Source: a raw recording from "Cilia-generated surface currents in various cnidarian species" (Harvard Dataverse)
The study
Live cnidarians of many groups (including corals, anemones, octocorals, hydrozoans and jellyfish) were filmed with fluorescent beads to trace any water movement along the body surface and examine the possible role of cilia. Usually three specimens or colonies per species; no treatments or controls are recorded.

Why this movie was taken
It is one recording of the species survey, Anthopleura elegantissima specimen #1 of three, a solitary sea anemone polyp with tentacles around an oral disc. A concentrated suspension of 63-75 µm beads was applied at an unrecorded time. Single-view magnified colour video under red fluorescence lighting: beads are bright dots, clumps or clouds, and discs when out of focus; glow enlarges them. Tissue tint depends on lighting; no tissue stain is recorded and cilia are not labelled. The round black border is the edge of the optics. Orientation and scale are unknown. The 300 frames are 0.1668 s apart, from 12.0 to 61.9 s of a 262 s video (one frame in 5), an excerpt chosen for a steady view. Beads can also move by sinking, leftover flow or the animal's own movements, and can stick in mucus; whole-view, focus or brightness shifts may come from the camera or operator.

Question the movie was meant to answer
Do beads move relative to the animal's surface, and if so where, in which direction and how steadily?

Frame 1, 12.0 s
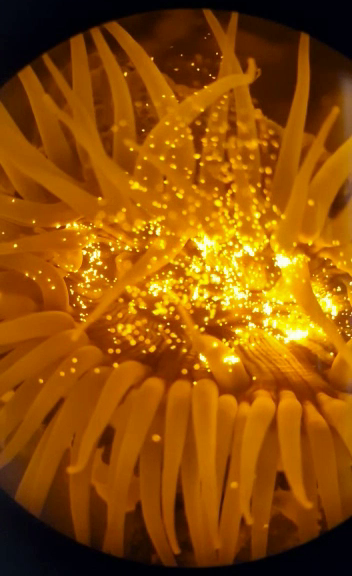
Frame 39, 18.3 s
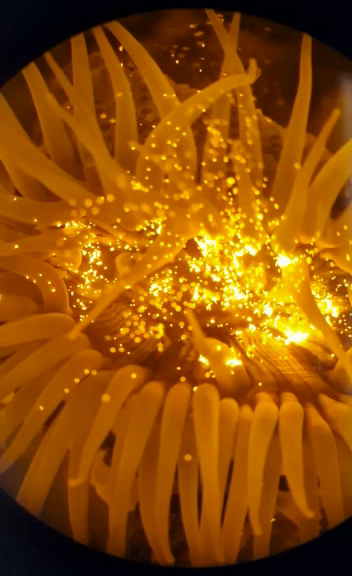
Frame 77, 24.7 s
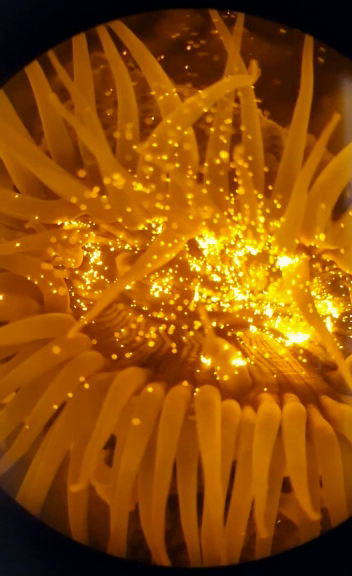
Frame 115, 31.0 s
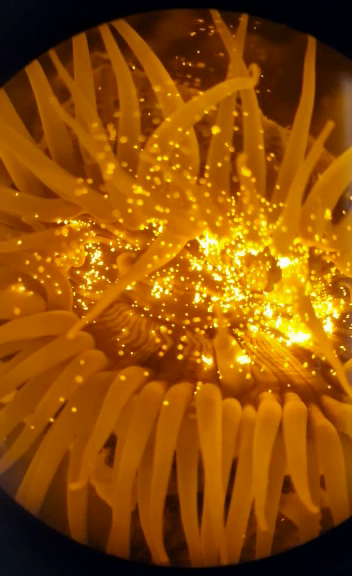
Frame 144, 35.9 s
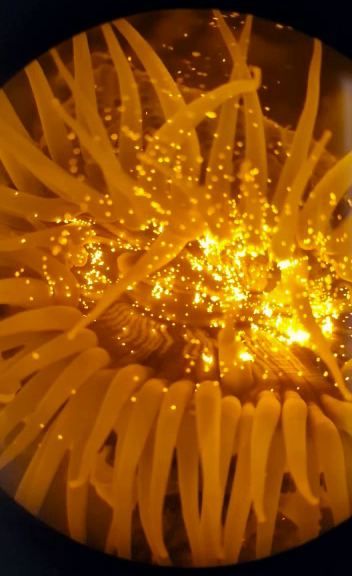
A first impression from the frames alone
One large far bead or clump follows a sinuous path, slows, then turns sideways and speeds up. Seen in frames: the clump moves tipward while drifting gently downstream until about 19 s, then drifts back upstream until about 46 s, and then turns downstream again. Its projected pace falls to around half by the mid-forties, but its sideways motion clearly increases by 57-60 s. The notes describe the slowing and late sideways swing, but not the two reversals of sideways drift or the renewed speed. Inference: one fading pulse moving in a fixed direction does not predict this. A path through a three-dimensional recirculation cell, or out of the crown's sheltered zone into another current, would fit. Changes in depth could alter the projected speed.

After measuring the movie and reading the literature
Drifting bead clump is caught by passing stream
A clump of tracer beads really does drift in an S-shaped path over a sea anemone's far tentacles and then turn sideways, and its last turn comes as nearby beads are also moving that way in a passing stream, but what drives the stream, and whether it was new or lay at another depth, was not shown.

First, what cannot be tested: depth, ciliary action and repetition. The movie is one flat view, a 50 s excerpt, with no arrested or dead animal. Cause is therefore untested.

The path itself is real. One clump was followed in 300 of 300 frames. It moves out along the tentacles drifting right, turns left at 19.2 s, turns right at 46.4 s, and ends moving almost sideways. The legs are about 12, 34 and 38 px against jitter of 0.3 px; speed falls from 4.5 to 1.8 px/s and recovers to 3.8. The usable edge of the optics stays fixed and tissue drifts slowly, so the camera did not make this. Projection could make part of the speed changes, because the clump sharpens and shrinks throughout.

The interpretation is partly supported. A single fading pulse in one direction does not give this path. At the second turn the clump joined a rightward stream: free tracks going right in its neighbourhood were 25 of 50 before 45 s and 32 of 34 after. The box was chosen afterwards, but the main step survives correction for 96 tests (p=0.003). Upstream, fast rightward tracks rose to 12 of 21 at 41 s from at most 3 per block, and neighbours within 20 px changed sign with the clump. This favours a stream that strengthened in time, at about 60%.

Evidence against must stand beside it. Some rightward beads were present well before 45 s. Of five free beads followed across the switch all gained rightward speed, but only one reversed from left to right. The later beads are mostly sharper, so part of the change is another group or depth of beads arriving. A steady, depth-layered flow that the clump entered, close to the reader's idea, keeps about 30%. The first turn has no matching neighbours and is unexplained.

The driver is open. Left tentacles jerk at 41-46 s, but an earlier jerk at 31 s had no such effect. In specimen 2 two background regions reverse while tissue and substrate hold within 0.2 px, so moving water well away from a still crown is enough. Reversing free tracks occur in 2 of 2 other movies.

The nearest paper opened is the source, PMC13111671. It does not mention Anthopleura in the searched text, reports turning tracks in other species, and allows bead sinking up to 1 cm/min, which at a rough scale exceeds the clump's speed (inference). Nothing new is left beyond this one path. Its use is as a caution against reading suspended beads as surface currents. Depth-resolved tracks, repeated tentacle movements and a cilia-arrested animal would change this view.

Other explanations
1. Steady but depth-layered circulation, into which the clump moved as its depth changed (close to the reader's 'recirculation cell' or 'out of the sheltered zone'): about 30% for the second turn. For: the clump sharpens all through, fast rightward beads existed earlier, and later stream beads are sharp. Against: the upstream rise from at most 3 of 8-10 to 12 of 21 at 41 s, and 25/50 against 32/34 in the box. Depth-resolved tracking is needed and cannot be run.
2. Stream pushed by the anemone's own left tentacles (a sub-case of the best explanation): about 12% overall. For: left-edge tentacle activity peaks at 45 s, having risen from 41 s. Against: 1 of 2 jerks was followed by a box-wide switch, since the 30-31 s jerk was not; in specimen 2, 2 of 2 background regions reversed with tissue still.
3. Sinking and depth change: likely contributes to along-tentacle travel and apparent speed; alone, under 10% for both reversals. Stated bead sinking is below 1 cm/min, about 0.17 mm/s; adherent beads are 2.4-3.7 px wide, giving a very rough 20-30 µm/px and 0.04-0.14 mm/s for the clump (inference).
4. Wrong linking or camera shift: under 2%.
5. Ciliary current on tentacles: untested; no arrested control.
6. One fading pulse in a fixed direction: rejected for this clump.

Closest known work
PMC13111671 (opened), nearest: same dataset and method; reports turning bead tracks and zones of direction change. Left as new: only that one suspended clump in one A. elegantissima movie joins a rightward stream; no new mechanism.
PMC7200650 (opened in passages): ciliary vortices of 200-500 µm in Porites lutea that vanish on arrest. Same: recirculating paths near a cnidarian. Differs: coral, imposed flow, and has the control missing here.
PMC10038146 (opened in passages): simulated gorgonian polyps slow flow, with a reversed-flow zone downstream. Same as the sheltered-zone idea; differs: computed, octocoral, steady stream.
PMC12377810 (abstract only): tentacle pulsation drives flow in pulsating corals; a lead only.
One search for A. elegantissima, cilia and water flow found no flow paper.

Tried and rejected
Wrong linking, camera shift, repeated frames: rejected. First optics-edge measure hit a tentacle; replaced by arcs (then 10). Comparison with the flow at each place on the path gave small mixed samples; only the late stream was clear. An earlier draft said the rightward stream was not seen before 45 s; that was too strong, since rightward beads were present earlier, and the time-varying explanation was lowered from 80% to 60%. Image area reaches nonsense values (above 100 px) where a bead sits on bright tissue, so it is only a rough focus guide. Medians over slow beads are dominated by stuck beads; heading ranges are inflated by noise; neither is relied on.

